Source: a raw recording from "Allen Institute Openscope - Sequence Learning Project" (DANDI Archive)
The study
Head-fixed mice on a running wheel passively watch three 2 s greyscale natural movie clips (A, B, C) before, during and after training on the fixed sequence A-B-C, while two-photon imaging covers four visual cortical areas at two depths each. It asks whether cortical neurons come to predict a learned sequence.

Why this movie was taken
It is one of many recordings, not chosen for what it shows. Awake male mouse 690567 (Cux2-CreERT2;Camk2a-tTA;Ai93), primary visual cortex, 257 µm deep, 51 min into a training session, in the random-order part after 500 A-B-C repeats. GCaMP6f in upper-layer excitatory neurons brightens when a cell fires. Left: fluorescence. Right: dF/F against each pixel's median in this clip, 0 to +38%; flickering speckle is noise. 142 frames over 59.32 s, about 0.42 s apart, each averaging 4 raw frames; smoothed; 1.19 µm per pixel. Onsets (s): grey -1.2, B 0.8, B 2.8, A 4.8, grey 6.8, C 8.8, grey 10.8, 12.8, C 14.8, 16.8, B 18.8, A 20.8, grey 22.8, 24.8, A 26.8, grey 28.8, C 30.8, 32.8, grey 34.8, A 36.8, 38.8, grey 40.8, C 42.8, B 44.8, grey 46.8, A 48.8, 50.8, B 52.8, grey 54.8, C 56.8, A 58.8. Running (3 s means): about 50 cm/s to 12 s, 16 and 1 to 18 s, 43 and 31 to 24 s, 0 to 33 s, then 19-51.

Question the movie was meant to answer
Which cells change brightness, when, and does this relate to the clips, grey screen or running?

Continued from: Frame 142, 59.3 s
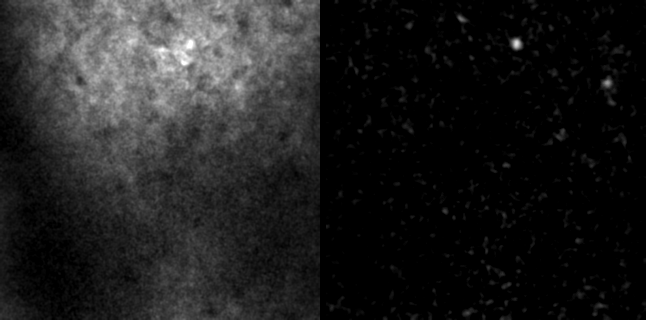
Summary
Upper-layer excitatory neurons in this awake mouse's visual cortex combine visual input with feedback and running-related signals. GCaMP6f reports their spike bursts as fast rises and slower calcium clearance; in wide fields of this mouse line even paired spikes are often missed (PMC8060029), so dark cells need not be silent. A few neurons flashed at a time and the active set changed often within 0.4 s, but several cells returned at the same moments. One mid-field neuron fired in all 11 grey periods. A flank cell fired 1.3-1.5 s into four of five Bs (2.1, 4.2, 20.2, 54.3 s). A corner cell and a nearby trio fired 0.8-1.3 s into C while the mouse was slow or still (corner cell in all four Cs from 15.6 to 34.1 s, the trio mainly at 17.7 and 31.6 s, weaker at 33.7 s). A recruited cells mostly late (22.7, 38.7-40.4 s) or near onset, with little recurrence. Many flashes faded within one or two frames; larger ones decayed for over a second.

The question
Largely, for a few cells. The clearest link is to grey: the mid-field neuron rose in every grey period, strongly in eight and weakly in three (28.8, 34.8, 40.8 s), with only small signals outside grey apart from fading bursts. Repeats of C and late B resembled each other more than shuffled clips would; repeats of A did not. Running is not required for switching, which continued at rest (about 27-33 s), but it may gate responses: the corner cell and trio were dark in the Cs at 8.8 and 56.8 s, during running near 50 cm/s. Behavioural state is known to modulate visual cortical responses strongly (PMC9481246), but with seven Cs, time in the session is not excluded. Learned prediction is untestable here; the cell bright at 37.0 s had already fired before A (36.6 s).

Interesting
1. Grey-linked cells. Besides the mid-field neuron, a compact flank source about 10 µm wide, probably a cell body, burst late in four greys (0.4, 8.4-8.8, 48.4, 56.4 s) and faded through the following clip. At the matching place three days earlier it again fired late in some greys, two of them at rest. They may respond to blank screen, or to release from clip-driven suppression. The grey link is fairly certain, the cause unknown. Varying grey duration and luminance would test it.

2. State-dependent clip drive. C recruited similar cells in the slow or still Cs but mostly other ones during fast running. I am moderately confident. Many repeats sorted by speed and pupil size would separate state from time.

3. The diffuse signal is mostly neuropil rather than screen light. It rises by about as large a fraction in fine bright structure as in the tissue overall, whereas added light would be uniform. It rises mid-B in all five Bs and early in the last A clips, with and without running across clips. A small light component is not excluded; recording with the laser off would test it.

4. A few mid-field cells stay bright in raw fluorescence with little change (at most about 7%). They may express more GCaMP6f, hold high resting calcium or fire tonically, which a median baseline would hide. A calcium-insensitive co-label or targeted electrical recording could separate these.

